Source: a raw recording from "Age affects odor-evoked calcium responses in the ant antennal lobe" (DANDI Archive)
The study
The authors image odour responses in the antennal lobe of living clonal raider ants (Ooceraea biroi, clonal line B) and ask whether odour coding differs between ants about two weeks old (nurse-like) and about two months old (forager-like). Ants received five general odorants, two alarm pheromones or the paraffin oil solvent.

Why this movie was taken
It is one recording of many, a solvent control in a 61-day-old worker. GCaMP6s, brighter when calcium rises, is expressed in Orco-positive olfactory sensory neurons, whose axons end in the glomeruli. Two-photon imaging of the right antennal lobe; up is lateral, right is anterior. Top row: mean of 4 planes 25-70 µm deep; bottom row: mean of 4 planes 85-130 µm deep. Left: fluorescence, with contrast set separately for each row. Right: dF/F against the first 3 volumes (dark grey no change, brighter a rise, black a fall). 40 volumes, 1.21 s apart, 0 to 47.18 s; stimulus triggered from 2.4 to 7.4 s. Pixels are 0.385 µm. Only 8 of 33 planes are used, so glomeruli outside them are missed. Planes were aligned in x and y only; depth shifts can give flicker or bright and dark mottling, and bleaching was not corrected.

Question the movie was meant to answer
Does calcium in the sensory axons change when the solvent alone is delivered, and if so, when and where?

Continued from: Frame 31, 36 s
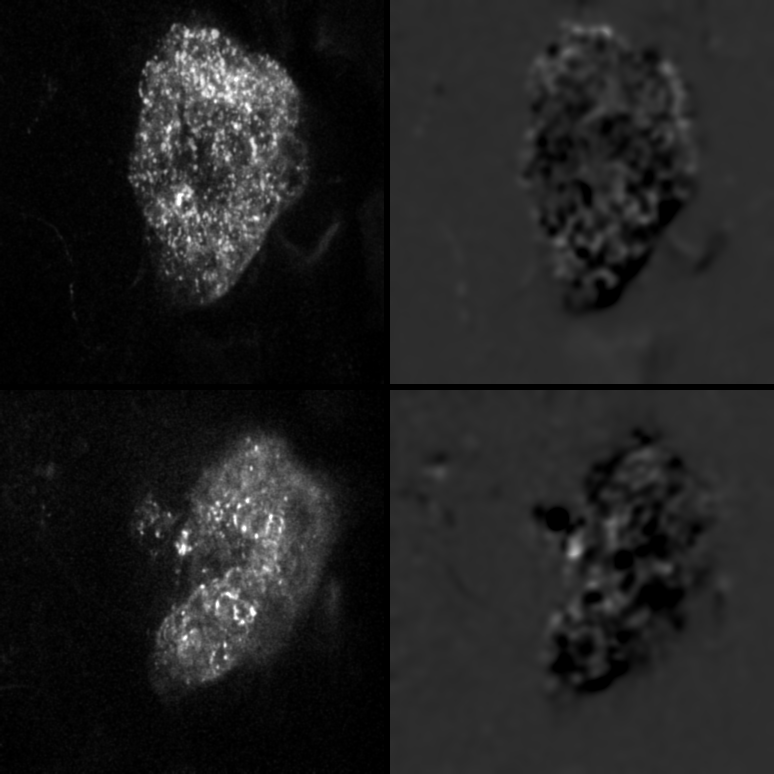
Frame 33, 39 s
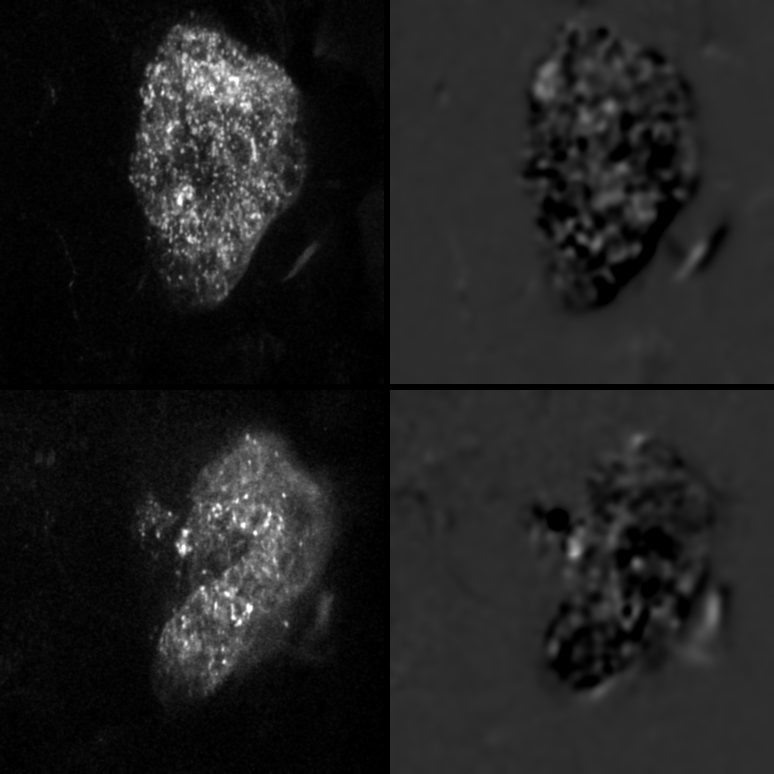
The superficial lobe swings out again by 38 s and largely holds that position through 39 s, while the deep lobe moves back near its starting anatomy, and the sensory axons still show no convincing calcium response about 31 s after the solvent trigger ends. The process beside the superficial lobe straightens from a hook into a single strand, while its deep counterpart brightens along the anterior border, with a fall beside each. Both remain visible, so one structure crossing the planes obliquely explains this better than a complete exchange between depths.

The compact rise near the superficial lateral posterior border returns at 38 s and persists. Its loss on settling at 36 s and return with displacement favour axon varicosities re-entering the planes, although intermittent local activity is not excluded.

At depth the medial ring profile stays intact, so the two depths are out of step again. By 39 s the medial part darkens over a rounded territory beside a thin bright rim, much as at 5 s, and the mid-lobe falls merge; a small sideways offset fits this better than inhibition. The posterior cluster's dark spot and neighbouring bright puncta persist even in this position, further evidence that the swings did not create them.

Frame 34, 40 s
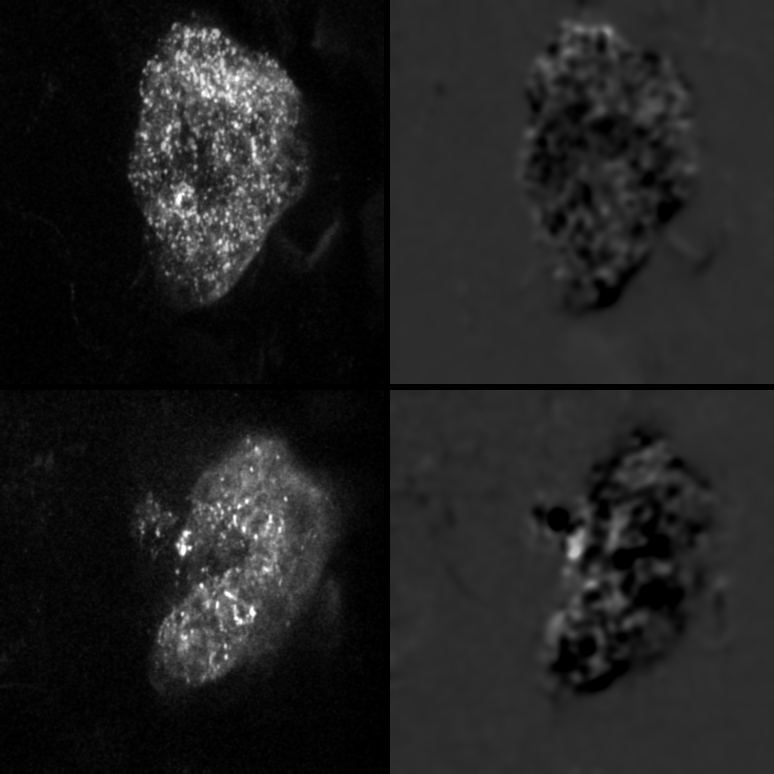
The superficial lobe snaps back toward rest within one volume, and about 32 s after the solvent trigger ends its sensory axons still show no convincing calcium response. The process beside it regains its hook, the superficial ring profile sharpens, and the compact rise near the lateral posterior border disappears. That rise has now gone with settling at both 36 and 40 s, which makes intermittent local firing less likely than axon varicosities moving through the planes.

The deep lobe does not simply follow. Its medial ring profile stays in view while the neighbouring process fades, but the tissue sits slightly farther from its starting anatomy than at 39 s. Thin rises at its lateral and medial ends both flip to falls, fitting a change in the lobe's tilt or outline better than simultaneous inhibition at opposite ends. The deep anterior dark patch grows again, supporting a drifted position, perhaps with bleaching.

The superficial anteromedial edge recovers only partly. The posterior cluster's dark spot persists, and the neighbouring puncta rise from about 60% to over 75% above baseline. Calcium is probably still climbing in those few axons, although the change of position may add to it.

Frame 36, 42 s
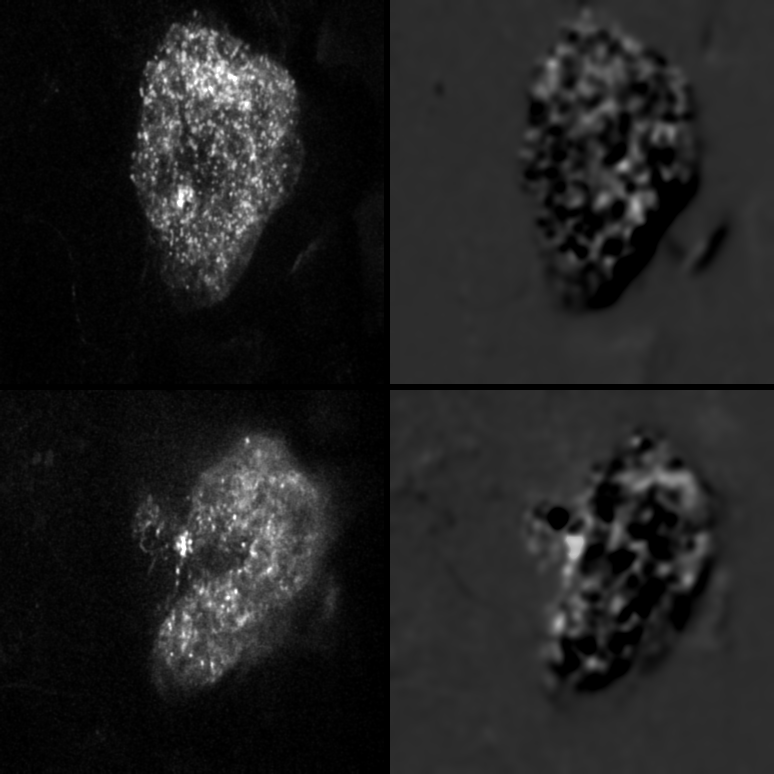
The superficial lobe stays near rest through 41 s, then both depths swing out by 42 s, and about 35 s after the solvent trigger ends the sensory axons still show no convincing solvent response. The process beside the superficial lobe moves first: its hook becomes a bright curved strand at 41 s while the ring profile and cleft hold, then it dims as the ring closes into a compact clump and the anteromedial edge darkens broadly. The process may shift separately from the rest of the lobe, again suggesting uneven deformation.

At depth, the medial ring holds through 41 s and then vanishes, and looped strands appear in and beside the posterior cluster. A bright band now spans the lateral anterior part. Local terminal activity is conceivable, but its onset with lost anatomy and a dark strip farther along the anterior border favours displaced neuropil; persistence after settling would test this.

The posterior cluster's dark spot persists at both positions. The neighbouring puncta are now brighter than before, over 75% above baseline both at 41 s, before the swing, and at 42 s, so movement alone does not account for their rise.

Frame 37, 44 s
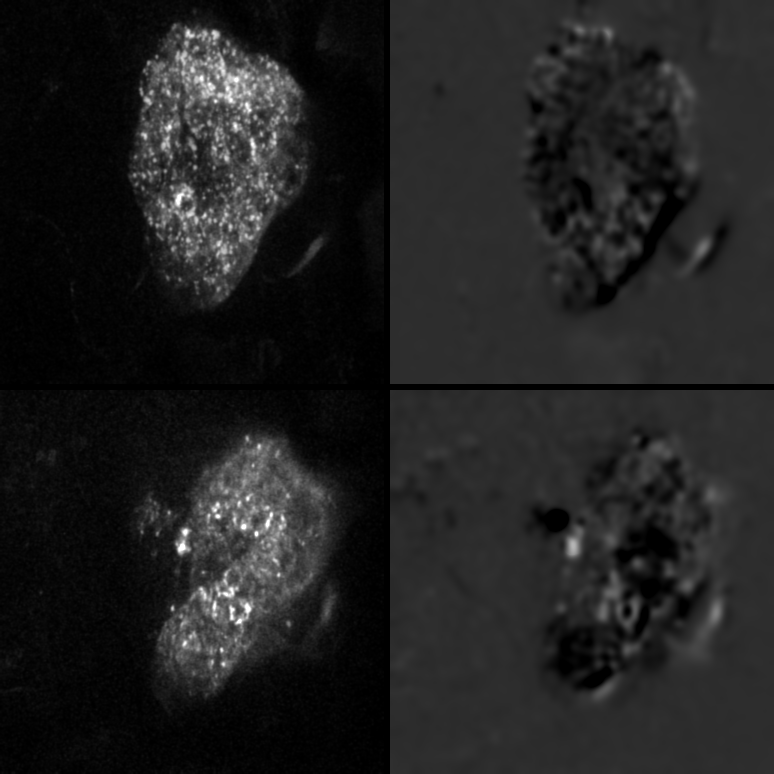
The lobe returns most of the way toward rest within one volume, and about 36 s after the solvent trigger ends its sensory axons still show no convincing calcium response. The bright band across the deep lateral anterior part fails its persistence test: it collapses as the medial ring and mid-lobe puncta re-form and the looped strands at the posterior cluster vanish, so displaced neuropil explains it better than terminal activity. The superficial ring and cleft reopen too.

The settling is incomplete. The process is visible at both depths, with paired rises and falls, fitting an oblique structure slightly off its starting position. The deep medial ring leaves a bright outline beside a dark crescent, as a small offset of the same axons would. The medial tip stays dark over a rounded territory; lower firing is possible, but the bright rim beside it favours displacement.

The posterior cluster's dark spot persists, while the neighbouring rise shrinks but remains, so movement probably contributes to its size without fully explaining it.

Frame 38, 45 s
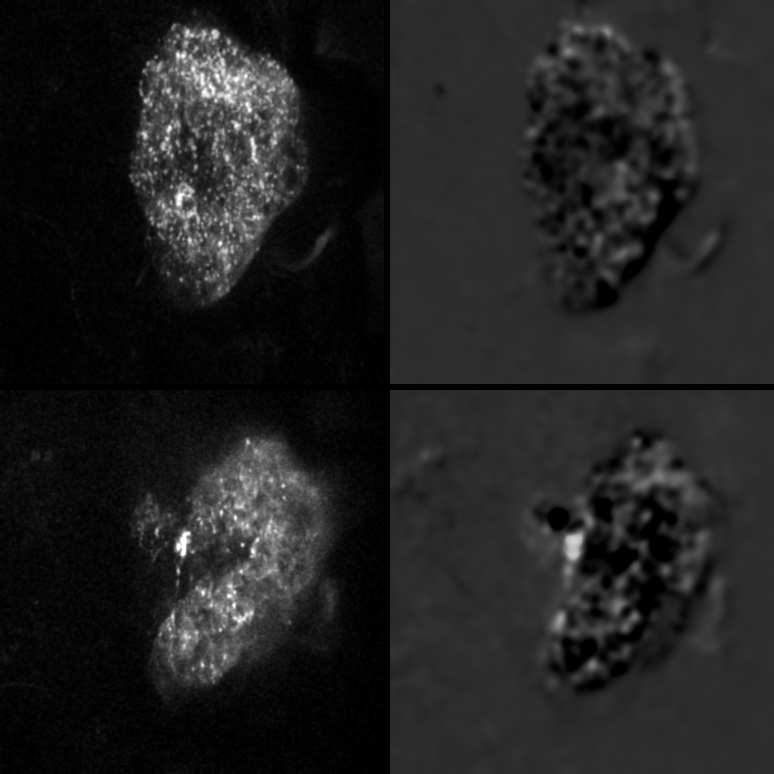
The deep lobe swings out again while the superficial lobe stays closer to rest, and about 37 s after the solvent trigger ends its sensory axons still show no convincing calcium response. At depth the medial ring profile vanishes and the central hollow widens, yet the process beside the superficial lobe regains its hook and its deep counterpart fades. The process thus again moves independently of the deep lobe and is a poor gauge of its position. Uneven deformation, or movement partway through the scan, fits better than one rigid shift.

The dark territory at the deep medial tip breaks into mixed rises and falls and loses its bright rim, further favouring displacement over reduced firing. A fainter lateral anterior band returns with the displacement, as at 42 s.

The puncta beside the posterior cluster brighten, and the beaded, axon-like strand running medially from them comes back into view. Their rise therefore grows as this anatomy re-enters the planes, so movement explains part of it, but they also stayed bright at 44 s without the strand, which supports local activity. The cluster's dark spot persists.

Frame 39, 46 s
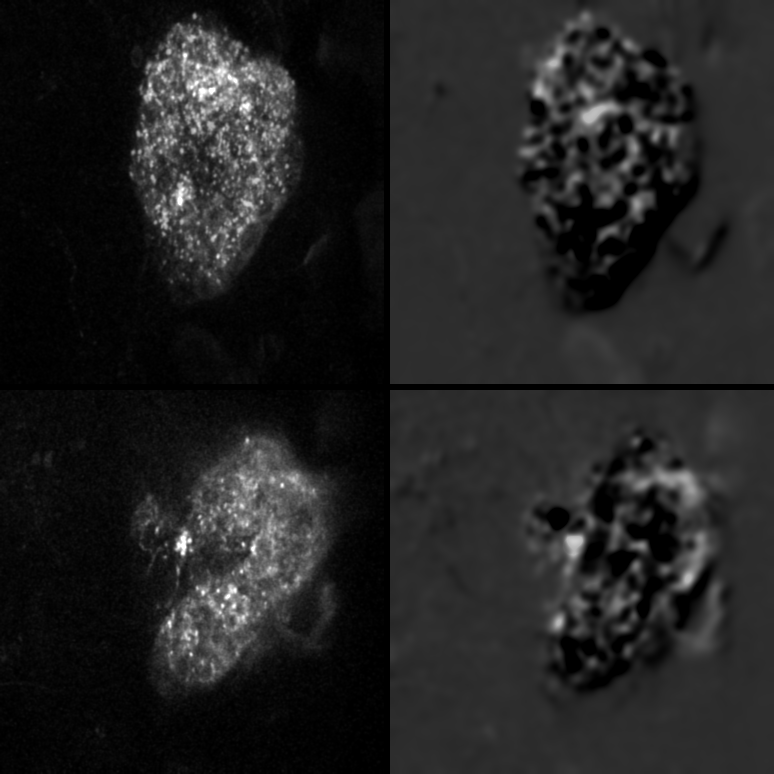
The superficial lobe now swings out, one volume after the deep lobe, and about 39 s after the solvent trigger ends the sensory axons still show no convincing calcium response. Superficially, the ring profile closes into a clump, the hooked process thins to a faint strand and the anteromedial edge darkens deep into the medial half. The superficial lobe led at 12 and 31 s, so this reversed order is hard to explain by scan timing alone and favours uneven deformation.

A compact, curved rise appears in the superficial lateral half, in much the same region as at 17 s. Local terminal activity is possible, but its onset with displacement, and the earlier rise's collapse on settling, favour varicosities entering the planes.

At depth, the neighbouring process opens into a loop and the lateral anterior band strengthens, both fitting further displacement. The puncta beside the posterior cluster stay bright but their rise shrinks as the beaded strand thins, again tying part of it to movement. The cluster's dark spot persists.

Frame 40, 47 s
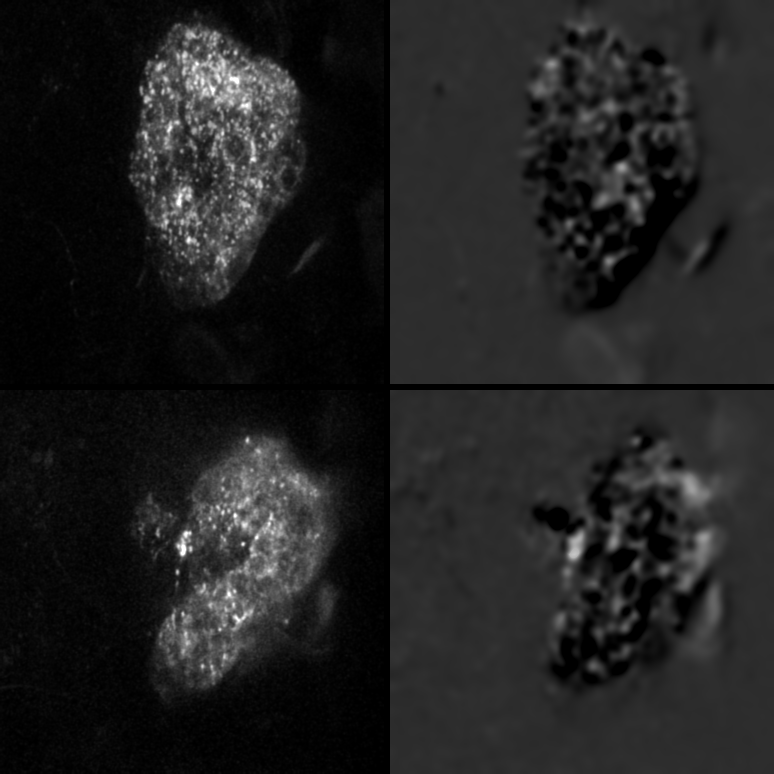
The superficial lobe settles partway while the deep lobe stays displaced, and the recording ends, about 40 s after the solvent trigger, with no convincing calcium response in the sensory axons. The superficial curved rise collapses as the ring and cleft reopen and much of the medial darkening breaks up, so varicosities leaving the planes explain it better than terminal activity. The return is mixed: the anteromedial edge stays dark, rounded hollows show at the anterior margin as at 35 s, and the neighbouring process is a short strand without its hook.

At depth the central hollow remains and the process's loop blurs. The posterior cluster's bundle ends roughly half as bright as at the start, far more than the lobe's overall dimming of under 10%, so uniform bleaching is not enough. The puncta beside it end about 70% above baseline. Opposite slow calcium changes in neighbouring axons fit both, with local drift as the main alternative.

Across the movie, no glomerulus-sized rise began with the puff and outlasted a change in position. Solvent alone therefore probably evoked no strong response in these planes, but movement could hide weak ones, and unsampled glomeruli remain untested.

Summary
Orco-positive sensory neurons carry odour signals from the antenna to glomeruli in this ant's antennal lobe, where terminal calcium drives transmitter release. GCaMP6s reports that calcium, but resting brightness also depends on indicator level. At 0 s the axons formed dense puncta and a few ring profiles, with near-flat dF/F. The deep lobe began moving at 3.6 s, during the solvent stimulus, partly settled by 7 s, then both depths shifted at 10 s. The lobe kept swinging and returning, with a large shift at 17 s, near-returns of the superficial lobe at 30, 36 and 40 s, and displacement again at 42 s and the end. Most compact rises came and went with ring profiles and a cleft, so axons entering and leaving the planes explain them. Shallow and deep parts often moved out of step, which suggests uneven deformation. Muscle or haemolymph pressure probably drove this. Two slow local changes did not follow the swings: an axon bundle in the posterior cluster dimmed from the first volumes, and neighbouring puncta brightened from 23 s.

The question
The movie answers only partly. I saw no convincing calcium response to solvent: from 2.4 to 7.4 s no glomerulus-sized rise appeared, and the changes were mainly paired rises and falls along tissue borders. Later superficial rises, recurring in the same two places from 10 s on, vanished whenever the lobe settled. For comparison, alarm pheromone given to the same ant raised one compact patch in the deep medial lobe from about 8 s, peaking near 80% and lasting more than 15 s; nothing comparable occurred at that place here. The puncta beside the posterior cluster rose only from 23 s, too late for a simple solvent response. A strong response in these planes is therefore unlikely. Movement could hide weak or brief ones, three volumes make a thin baseline, and unsampled glomeruli remain untested.

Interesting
1. Puncta between the posterior cluster and deep lobe rise from 23 s to over 75% above baseline, while a bundle in the cluster fades from before the puff to about half. Both changes remain at 36 and 44 s, when the deep lobe resembles its early positions, so slow calcium changes in these axons are likelier than the swings; confidence is moderate, because local drift is possible. In another ant given solvent, puncta at a similar site brightened at 3.6 s and stayed bright; in a third they did not. Registering all 33 planes in three dimensions, with a calcium-insensitive marker, would separate the causes.

2. Movement begins about 1.2 s after the trigger and recurs. Shifts at a similar time appear in some other recordings, including solvent, but not clearly in all, so a behavioural reaction to airflow is possible and not shown. I am fairly sure of the movement, not its cause. Faster imaging with video of the antennae and mouthparts, across puff and no-puff trials, would test it.

3. Axons outline hollow rounded profiles (0, 30 and 47 s). They may terminate mainly at glomerular rims, as antennal axons do in honeybees (PMC4148592), leaving cores to other neurites; confidence is moderate. Co-labelling synapses, projection neurons and glia would show whether the hollows are glomerular cores, tracheae or other unlabelled tissue.

